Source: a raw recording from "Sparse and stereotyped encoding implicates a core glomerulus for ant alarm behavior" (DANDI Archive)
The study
The authors image odour-evoked calcium in the antennal lobe, the brain's first smell centre, of living clonal raider ants (Ooceraea biroi). They ask how alarm pheromones are represented across glomeruli and how alike this is between individuals, using alarm pheromones, general odorants and a paraffin oil control.

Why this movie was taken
It is one of many trials in the unilateral alarm pheromone set, not chosen for what it shows. A worker (92-99 days adult; ObirOrco-QF2, 15xQUAS-GCaMP6s, ie1-DsRed) received 48% 4-methyl-3-heptanol from 2.3 to 7.3 s. GCaMP6s in olfactory sensory neuron axons brightens as calcium rises. Right antennal lobe; up is lateral, right anterior, though the picture may be rotated or mirrored. Two-photon, 40 volumes about 1.2 s apart, 0-47.18 s; 0.385 µm per pixel, each panel about 148 µm wide. Left: fluorescence, maximum projection of 8 planes (35-140 µm deep, 15 µm apart), dim planes brightened. Right: largest dF/F among those planes against the first two volumes, black 0% or less, white +150%; falls are not shown. Sideways movement was cancelled per plane; depth drift was not, and movement can cause speckle, patches or bright edges. Depth is merged, and planes in between are omitted.

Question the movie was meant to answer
Does calcium in the antennal lobe change around this odour pulse, and if so where, when and for how long?

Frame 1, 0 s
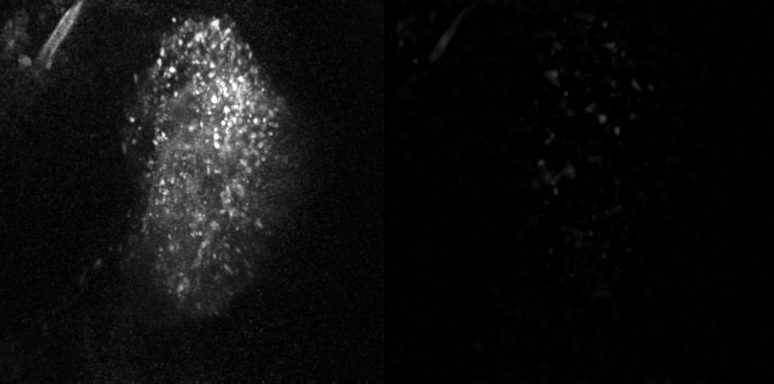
The antennal lobe, the ant's first smell centre, is waiting at rest for an alarm signal. Olfactory sensory neurons in the antenna carry odorant receptors paired with the co-receptor Orco, and their axons end here in glomeruli. In insects generally, axons from neurons with the same receptor converge on the same glomerulus, so an odour's identity becomes a pattern of active glomeruli. Clonal raider ants have about 500. When receptors open, spikes reach the terminals, calcium enters through voltage-gated channels and transmitter is released onto projection neurons and local interneurons, which are unlabelled here. GCaMP6s therefore reports the sensory input to the lobe, not its output.

4-methyl-3-heptanol, an alarm pheromone, will arrive at 2.3 s; the test is whether it recruits a few glomeruli or many, and for how long. Now the labelled axons fill an elongated lobe, with dense bright puncta toward its lateral end that are probably varicosities or terminals with high resting fluorescence, rather than activity. No glomerulus stands out in dF/F: only faint, scattered specks appear, as expected from noise or slight movement, since this volume is itself half of the baseline. Tonic activity already present would be hidden in that baseline.

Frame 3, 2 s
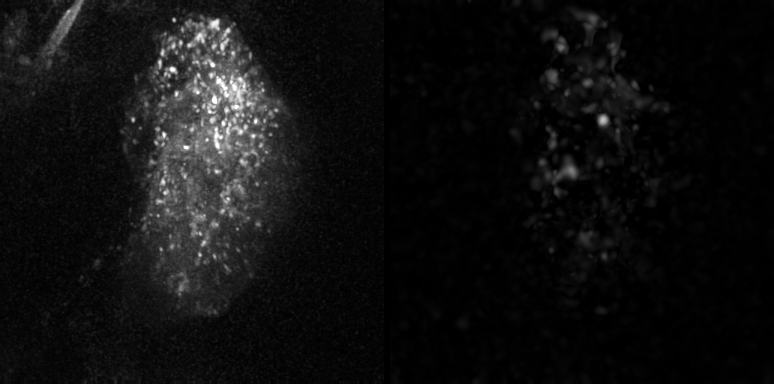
The sensory axons may be just starting to respond, but this volume cannot yet separate odour input from movement. It is stamped about 2.4 s, barely 0.1 s after the pulse begins; even if its roughly 1.2 s scan only starts then, odour has little time to reach the antenna, open receptors and drive enough calcium into terminals for the slow GCaMP6s to brighten. Small patches nonetheless rise in dF/F, mainly in the lateral half of the lobe: one compact spot and a more diffuse patch posteromedial to it stand out from many weak ones.

Several of these sites, including the two strongest, were already faintly raised at 0 s and subsided at about 1 s. That recurrence favours fluctuating resting activity or a small depth shift over an odour-selected set of glomeruli. Puncta also change shape across the whole lobe in this one step, far more than between the first two volumes, which fits a shift. A true response should grow into coherent, glomerulus-sized areas that outlast the next volumes.

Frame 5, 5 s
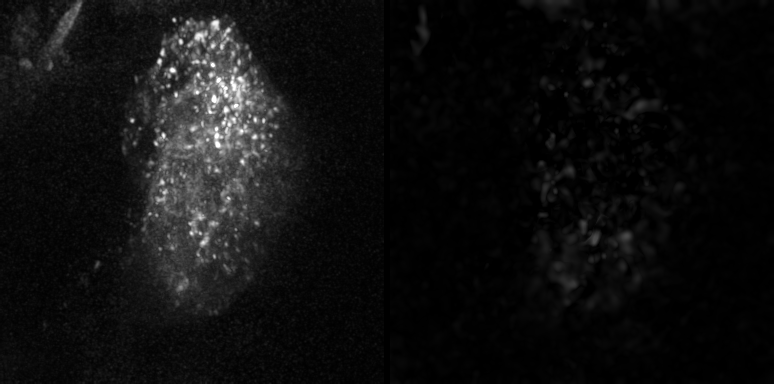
No strong, sustained alarm-pheromone response has emerged in the sensory axons, although odour has been on for about 2.5 s. At about 3.6 s the lateral spots from the last note persisted, and a diffuse patch about 13 µm across, plausibly one glomerulus, became clear near the lateral end. By 4.8 s the compact spot has vanished and that patch has nearly faded, while faint signal spreads through the medial third.

So many sites changing together within one volume, during continuing odour, is hard to explain by calcium clearance alone. A depth shift is likelier: a strip of tissue beside the fibre outside the lobe, where no glomerulus lies, now registers in dF/F too. Such a shift could also hide a real response, so the lateral patch remains undecided. One small medial patch, nearly absent at 2.4 s, appears at 3.6 s and stays in place at 4.8 s; it is a weak candidate for odour-driven input, though it rose while the tissue was shifting.

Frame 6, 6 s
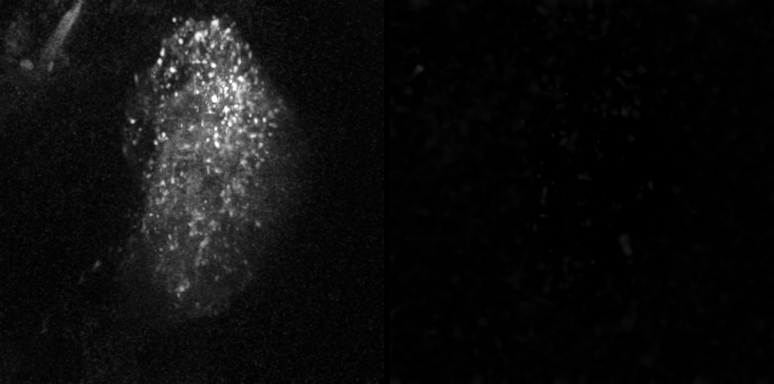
The sensory axons show no sustained alarm-pheromone response here, although odour is still flowing at about 6.0 s. Nearly all of the faint dF/F across the medial third has vanished in one volume, along with the signal in the strip beside the fibre outside the lobe. Receptor adaptation could reduce input, but calcium and GCaMP6s would rarely clear so fast everywhere at once, so tissue returning from a depth shift is likelier.

Much of the lobe is now blacker in dF/F than the faintly noisy surroundings, suggesting terminals at or below baseline in all eight planes. Presynaptic inhibition by local interneurons could lower terminal calcium, but movement or bleaching could too, and falls are not displayed.

One medial patch, roughly 5 by 8 µm, remains near a site raised at 4.8 s, but at about a third of that brightness and with its brightest point some 5 µm more medial. It could be part of a weakly driven glomerulus or a different structure, so it stays unproven.

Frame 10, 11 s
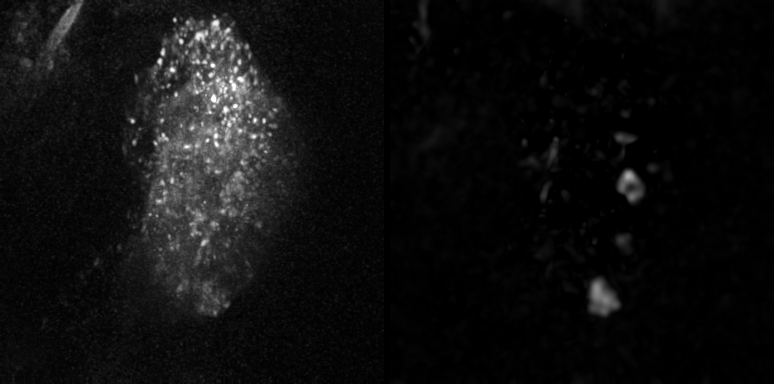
A small set of glomeruli is now receiving odour-driven input: calcium is rising in sensory axon terminals at fixed sites. A patch about 12 by 14 µm at the medial end appears faintly at about 7.3 s. A ring about 10 by 13 µm, anterior in mid-lobe, joins by 8.5 s. Both strengthen through 10.9 s, unlike the earlier flicker, and both also brighten in raw fluorescence. The ring may be one glomerulus with terminals concentrated in its outer shell; honeybee receptor axons mostly stay in the outer region of a glomerulus (PMC4148592).

The weak candidate between them rises alongside, so it now looks more credible. My earlier reading of little response was premature: input came late. Onset trails the nominal pulse by about 5 s and growth outlasts it, whereas projection neurons of a carpenter ant can peak within a second of odour onset (PMC2841603). Delayed delivery of the odour is likely: other trials of this set also lag, with rises starting at about 5-8.5 s, the earliest (to a related ketone, in another ant) while odour was still on. That weakens an off-response as the explanation, without excluding it here.

A new arc lateral to the ring needs confirmation, and the thin posterior streaks could be movement. Most of the lobe stays dark, suggesting sparse recruitment, as reported for alarm pheromones in this ant (PMC11265976).

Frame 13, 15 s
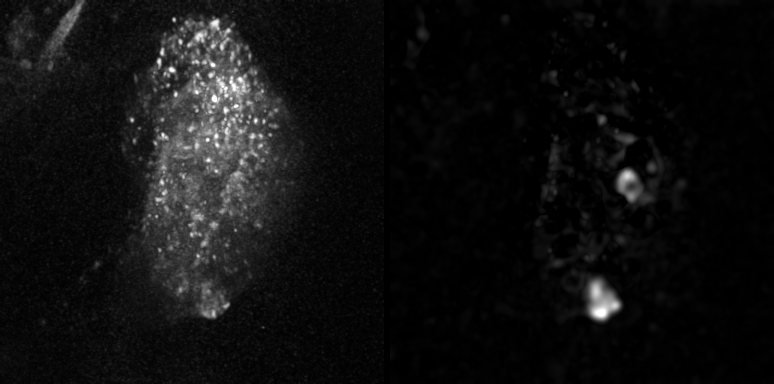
Calcium in the two main glomeruli is being held up, about 7 s after the nominal pulse ended. The anterior ring keeps its place, shape and near-plateau brightness through 14.5 s, and the medial patch stays level until 13.3 s. GCaMP6s decay alone should have dimmed them. The axons may still be firing, driven by late or lingering odour or by slow receptor deactivation. Alternatively, calcium released from stores inside the terminals could prolong the signal: in flies, 5 s of odour recruits such a component and terminal responses last 40-90 s (PMC3226658).

The medial patch then jumps within one volume, most strongly at its outer rim. Calcium may have risen further there, but a depth shift probably contributes: faint outlines, some ring-like, appear across the lobe at the same moment, and the lobe's medial edge sharpens in raw fluorescence. These thin outlines look more like displaced glomerular borders than newly recruited glomeruli.

The arc lateral to the ring persists in all volumes, making weak input there more plausible. The candidate between the two main sites falls to about half at 14.5 s, through either falling calcium or the shift.

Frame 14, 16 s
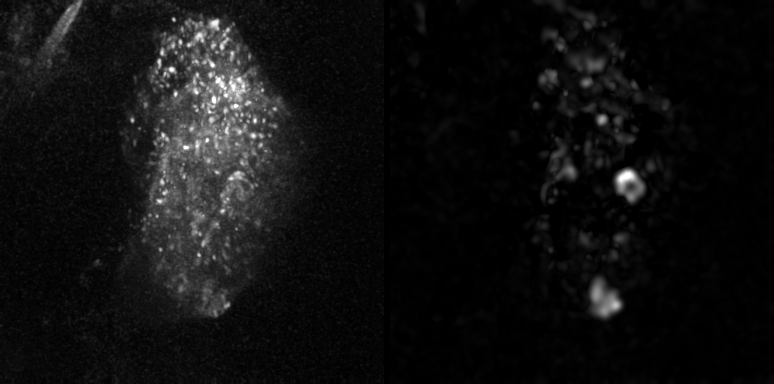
The two main glomeruli still hold raised calcium about 8.4 s after the nominal pulse ended, but this volume (about 15.7 s) mixes that activity with another probable depth shift. The anterior ring brightens and rounds out in place, and stands out more clearly in raw fluorescence. Its axon terminals may hold more calcium, or the optical section may now cut the glomerulus nearer its widest part.

The medial patch loses its bright outer rim in one volume, while its lobed form stays put. GCaMP6s rarely falls that fast, so the jump at 14.5 s was probably mostly movement, not a fresh calcium rise.

The thin outlines give way to lumpier patches in the lateral half and along the posterior edge as puncta change there too. They include the compact spot and the diffuse posteromedial patch already seen at 2.4-3.6 s, before the response began. The return of that same set argues for a recurring depth shift and against late recruitment of many glomeruli. The candidate between the two main sites returns at the same place, so its earlier fading was probably also the shift; the arc lateral to the ring persists, but faintly.

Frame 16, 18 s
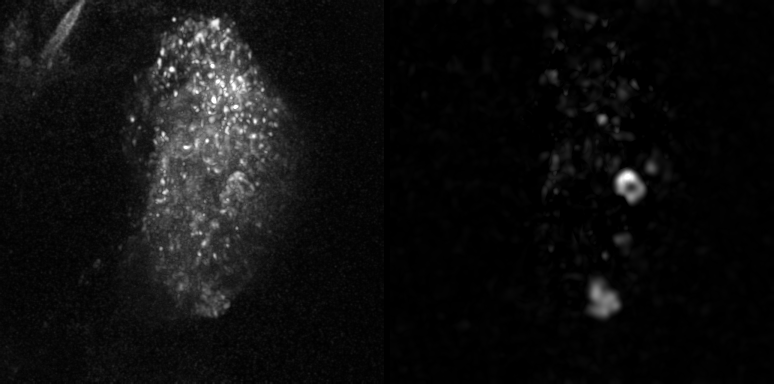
Calcium is still high in the anterior ring about 10.8 s after the nominal pulse ended. Most of the lateral patches persist through 16.9 s, then fade together by 18.1 s, as expected if the tissue moved partly back in depth. The ring loses only about a tenth and ends as bright as at 15.7 s, so its gain then was probably not just the changed section; its terminals likely hold raised calcium. Its dark centre survives too, which fits the idea that the axons end mainly in the glomerulus's outer shell, with its lateral side the strongest.

The medial patch keeps its lobed form and hardly changes.

The arc lateral to the ring fades to less than half along with the patches, which makes it less secure. A separate compact spot anterolateral to the ring, slowly strengthening since about 12 s, outlasts them, as does the candidate between the two main sites. Either could be a weakly driven glomerulus. However, the place matching the candidate stayed dark in two other alarm-odorant trials from this ant, so it is not a repeatable response unless those sections missed it.

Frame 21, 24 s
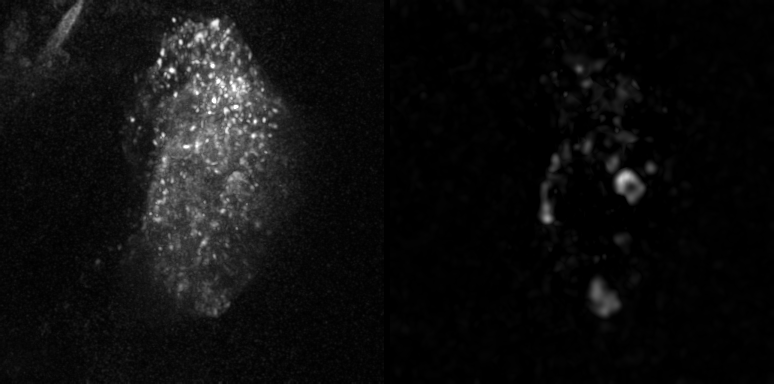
Calcium in the two main glomeruli is probably starting to wane, though it is still raised about 17 s after the nominal pulse ended. The anterior ring dips at 19.4 s, recovers at 20.6 s and eases slightly, then loses about a fifth in the last volume, lateral arc included. The medial patch brightens briefly at 21.8 s, probably through movement, and ends dimmer than at 18.1 s. A slow decline would fit axons firing less as odour clears or receptors adapt, or terminal calcium stores running down, but the ring's sudden last step may be movement.

A small patch beside the ring, on its posterolateral side, appears within one volume at 19.4 s, just when the movement-sensitive lateral patches are weakest, and then stays put while weakening. In raw fluorescence the rounded, punctate outline of a neighbouring glomerulus has come into view there, so a depth shift probably exposed its border. The spot on the ring's other side persists, as does the fainter candidate nearer the medial patch.

A chain of patches along the lobe's posterior edge lengthens and brightens towards 24.2 s while the main sites fade. Its thin, edge-following shape suggests drift more than late odour input, but delayed activity there cannot be excluded.

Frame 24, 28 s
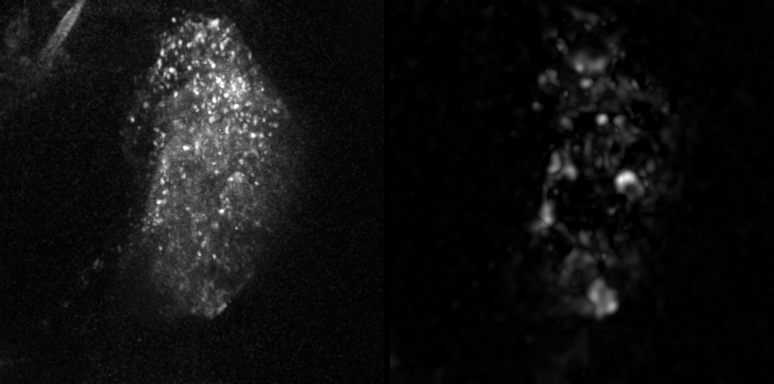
The anterior ring glomerulus probably still holds raised calcium about 20.5 s after the nominal pulse ended, but the lobe is shifting in depth and the signal is harder to read. The ring regains brightness at 25.4 s, and its lateral arc stays bright through 27.8 s while its medial side dims. One glomerulus's axons share a receptor and should decline together, so this lopsided change more likely reflects a tilted or displaced section. The steady waning I described at 24 s therefore does not clearly continue.

The medial patch is level or slightly dimmer until 26.6 s, then brightens in one volume, just as faint patches and outlines spread through the medial third and even beyond the lobe's edge. Signal outside the labelled axons points to movement, not a second wave of odour input.

The small sites flanking the ring weaken and change shape, and the candidate nearer the medial patch is lost among the new outlines. The compact mid-lobe spot, lateral to the ring, returns at 26.6 s and persists. It is the same spot that rose at 2.4-3.6 s, before any response, and again at about 16-17 s, so it is probably a varicosity that comes and goes with depth, not a glomerulus answering odour.

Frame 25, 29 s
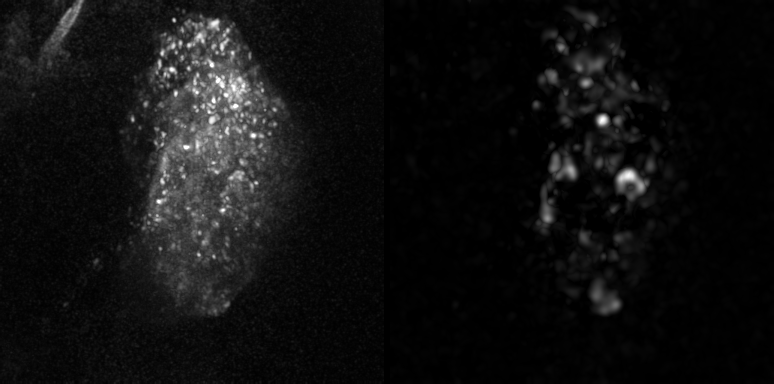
The ring glomerulus's sensory axons probably still hold raised calcium about 21.7 s after the nominal pulse ended. At about 29.0 s the ring's anterior side doubles in brightness in a single volume and its medial side recovers partly, making the ring nearly complete around its dark centre at the same site. This supports my view that its lopsided look at 27.8 s came largely from a displaced section, though the medial side stays well below the lateral arc.

The medial patch dims while keeping its lobed form, and the outlines around it and beyond the lobe's edge fade with it. Its brightening at 27.8 s was therefore probably movement too, so whether its input is waning faster than the ring's remains unclear.

The compact mid-lobe spot brightens further without spreading. At about 4-5 µm across it is smaller than either main glomerulus, which still suits a displaced varicosity, though local calcium could contribute. The posterior-edge patches persist, weaker at their medial end, with no clear sign of new odour input.

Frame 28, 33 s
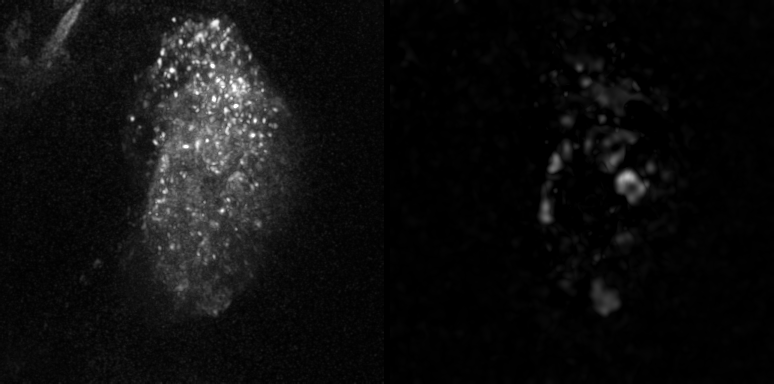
Calcium probably remains raised in the ring glomerulus about 25 s after the nominal pulse ended. The ring keeps its site and dark centre through four volumes, but its brightness, bright lateral arc included, falls by about a quarter between 29.0 and 32.7 s. That is a clear decline, yet too slow for indicator decay alone. Late or lingering odour, or slow receptor deactivation, could sustain firing; slow calcium clearance, or release from stores in the terminals, could prolong the signal without it.

In that last volume the compact mid-lobe spot, most lateral patches and one posterior patch fade together. Such a synchronous loss points to a depth shift, and supports reading the compact spot as a displaced varicosity. The ring survives the shift, so it is the more reliable signal. The medial patch brightens at its rim, then falls back dimmer but still lobed, so waning input cannot be separated from movement there.

Faint curved outlines just posterolateral to the ring gradually become clearer and outlast the fading patches. They may be borders of neighbouring glomeruli drifting into section; weak delayed input there is possible but unproven.

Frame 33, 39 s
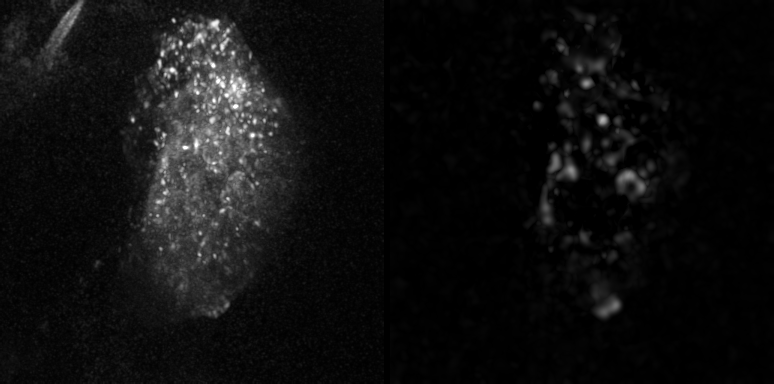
The ring glomerulus is slowly losing calcium but remains above baseline about 31 s after the nominal pulse ended. Its lateral arc dims gradually by about 38.7 s, while the site and dark centre stay fixed and the ring looks more even. Sensory firing is probably subsiding as lingering odour clears or receptors deactivate, with terminal calcium and GCaMP6s trailing behind; drift or bleaching could add to the loss.

The medial patch brightens along its medial rim at about 34 s, fades by 36 s, then brightens there again in the last volume. Since the lobe's edge lies here, repeated displacement explains this better than bursts of input.

The compact mid-lobe spot returns over the last two volumes along with other lateral spots and a patch inside the posterior edge. This supports a recurring depth shift exposing varicosities, not new recruitment. The curved outlines beside the ring break up and weaken, so delayed input there now looks less likely.

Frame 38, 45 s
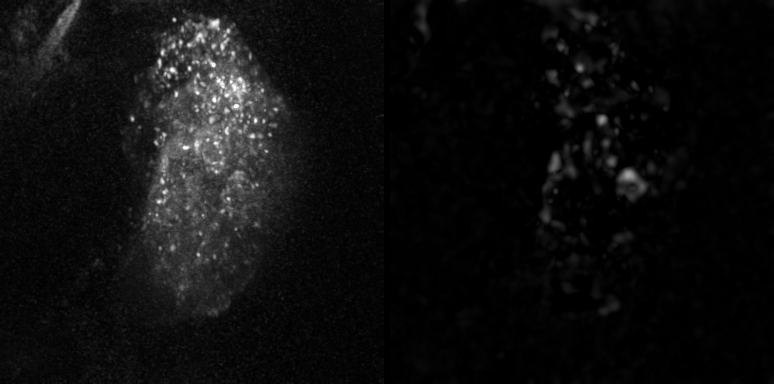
The ring glomerulus probably still holds raised calcium about 37 s after the nominal pulse ended, and the steady loss I described at 39 s does not continue. From about 41 s its lateral side regains brightness while its dark centre shrinks to a narrow gap. A section drifting into the glomerulus's outer shell, where terminals appear concentrated, would explain both without renewed firing, though a small calcium rise is possible.

The medial patch dims from about 40 to 42 s and is only faint by 44.8 s. Its sensory input may be ending sooner than the ring's. However, at 43.5 s broad patches flare across the medial third and past the lobe's edge, then vanish within one volume, too fast for GCaMP6s decay. The fibre outside the lobe then dims, and a strip of tissue beside it registers in dF/F, so movement probably contributes to the final loss.

The compact mid-lobe spot fades, then returns with that flare, again behaving like a displaced varicosity.

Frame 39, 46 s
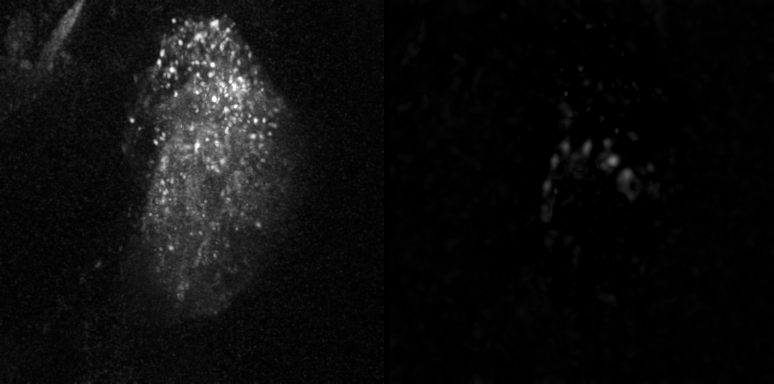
The ring glomerulus's sensory axons still appear to hold calcium above baseline at about 46 s, nearly 39 s after the nominal pulse ended, but the ring loses about two-thirds of its brightness in this one volume. It stays at the same site and its dark centre reopens, now nearer the anterior side. Most lateral patches, the compact mid-lobe spot and the strip beside the fibre fade together at the same moment, too widespread for calcium clearance. So the ring's drop is probably largely movement, after its much slower decline, and its filling-in at 44.8 s was probably a displaced section, not renewed firing.

The spot posterolateral to the ring goes the other way and brightens slightly, now with a faint curved border. It also first appeared, at 19.4 s, when the lateral patches were at their weakest, so it behaves like a structure exposed by the opposite shift more than an active glomerulus. The posterior-edge chain persists, but breaks into separate spots.

The medial patch is barely detectable, consistent with its input ending before the ring's, though drift prevents timing either ending securely.

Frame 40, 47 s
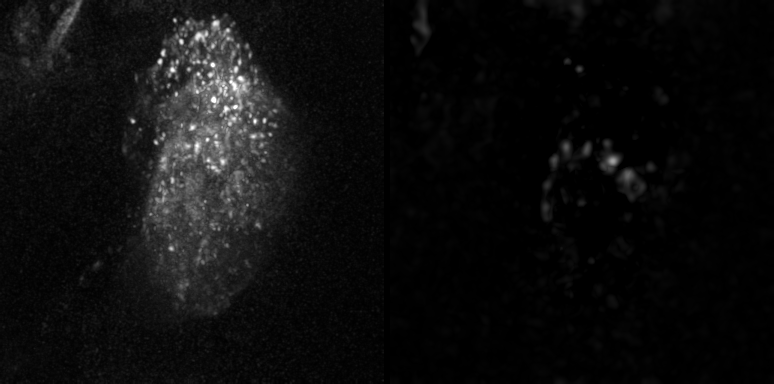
The ring glomerulus's sensory axons probably still hold raised calcium as the recording ends, about 40 s after the nominal pulse, so full recovery is never seen. The ring keeps its site and regains some of the brightness it lost at 46 s, but turns lumpier and its dark centre breaks up, while a strip beside the fibre outside the lobe and two lateral puncta register in dF/F again. This fits another shift in section better than new firing.

The spot posterolateral to the ring brightens again and is now the brightest site in the lobe. It sits on the punctate border of a neighbouring glomerulus in raw fluorescence, so drift exposing that border is likelier than odour input arriving 40 s late. The posterior-edge chain also persists, and slow drift could maintain it too. The medial patch is now lost among faint specks, consistent with its input having ended, though displacement could hide a remnant.

Overall, calcium probably rose in a few glomeruli, starting at about 7-8 s and lasting tens of seconds. Depth movement leaves the exact set and end times uncertain, and this trial alone cannot show that the alarm pheromone caused the rise.

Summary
Olfactory sensory neurons carry smell from the ant's antenna to glomeruli in the antennal lobe, where calcium entering their terminals triggers transmitter release; GCaMP6s reports this input. During the pulse (2.3-7.3 s), only weak, flickering signals appeared, mostly explicable by depth shifts. A medial patch then rose faintly at about 7.3 s and an anterior ring, probably one glomerulus, by 8.5 s. Both strengthened through 10.9 s while most of the lobe showed no rise. The ring was brightest at about 16-18 s, stayed near that level until about 23 s, then declined slowly with a time constant near 30 s. It fell abruptly at 46 s, probably largely through movement, and was dim but above baseline at the end. The medial patch faded sooner, faint by 44.8 s and lost among specks at 47 s. Such persistence exceeds GCaMP6s decay. Late or lingering odour or slow receptor deactivation may have kept the axons firing, or calcium stores in the terminals may have prolonged the signal, as in flies after 5 s of odour (PMC3226658). Repeated depth shifts produced outlines, the same recurring lateral patches, the spot posterolateral to the ring and perhaps the posterior-edge chain, so those are not secure responses.

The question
Yes, at two sites. Calcium rose in the anterior mid-lobe ring and the medial-end patch; a few weaker sites nearby are uncertain. The 11 s frame shows this best against 0 s; 24 and 33 s show both sites persisting, and 47 s shows a weakened ring and no clear medial patch. The rise began at about 7-8 s, around pulse end, and lasted at least 30 s medially and about 40 s in the ring, whose recovery was not seen. Two other alarm-odorant trials from this ant raised both sites, and two other ants given this odour showed a similar pair, all with a similar lag, so the two sites are repeatable. The candidate between them did not repeat in this ant. Depth drift, omitted planes and hidden falls leave the full set and end times uncertain. No paraffin oil trial was seen, so the rise cannot be tied strictly to the pheromone.

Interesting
1. The rise trails the nominal onset by about 5 s. Delayed odour delivery is likeliest, because other trials of the set also lag by about 2.5-6 s; one in another ant, to a related ketone, rose before the pulse ended, which an off-response would not do. Confidence is high in the lag, moderate in its cause. Measure odour arrival with a photoionization detector and vary pulse length: a delivery lag would keep onset fixed, whereas an off-response would follow pulse end.

2. The ring keeps a dark centre through most of the response, suggesting that terminals concentrate in the glomerulus's outer shell, as in honeybees (PMC4148592). Confidence is moderate, because shifts sometimes altered the centre. Finely spaced optical sections or immunostaining with a synaptic marker could test it.

3. The medial patch fades before the ring, which could mean that receptors differ in affinity or deactivation, or that inhibition differs between glomeruli. At about 40-42 s the medial patch keeps about 14% of its peak and the ring 38%; in two other ants given the same odour, the matching pair keep 17-19% and 36-45%. Drift alone is therefore unlikely to explain it, but a repeat in this ant showed a weaker ring that faded first, so confidence is moderate. Repeat with faster, depth-corrected imaging at several concentrations, then block GABA receptors to test for presynaptic inhibition.

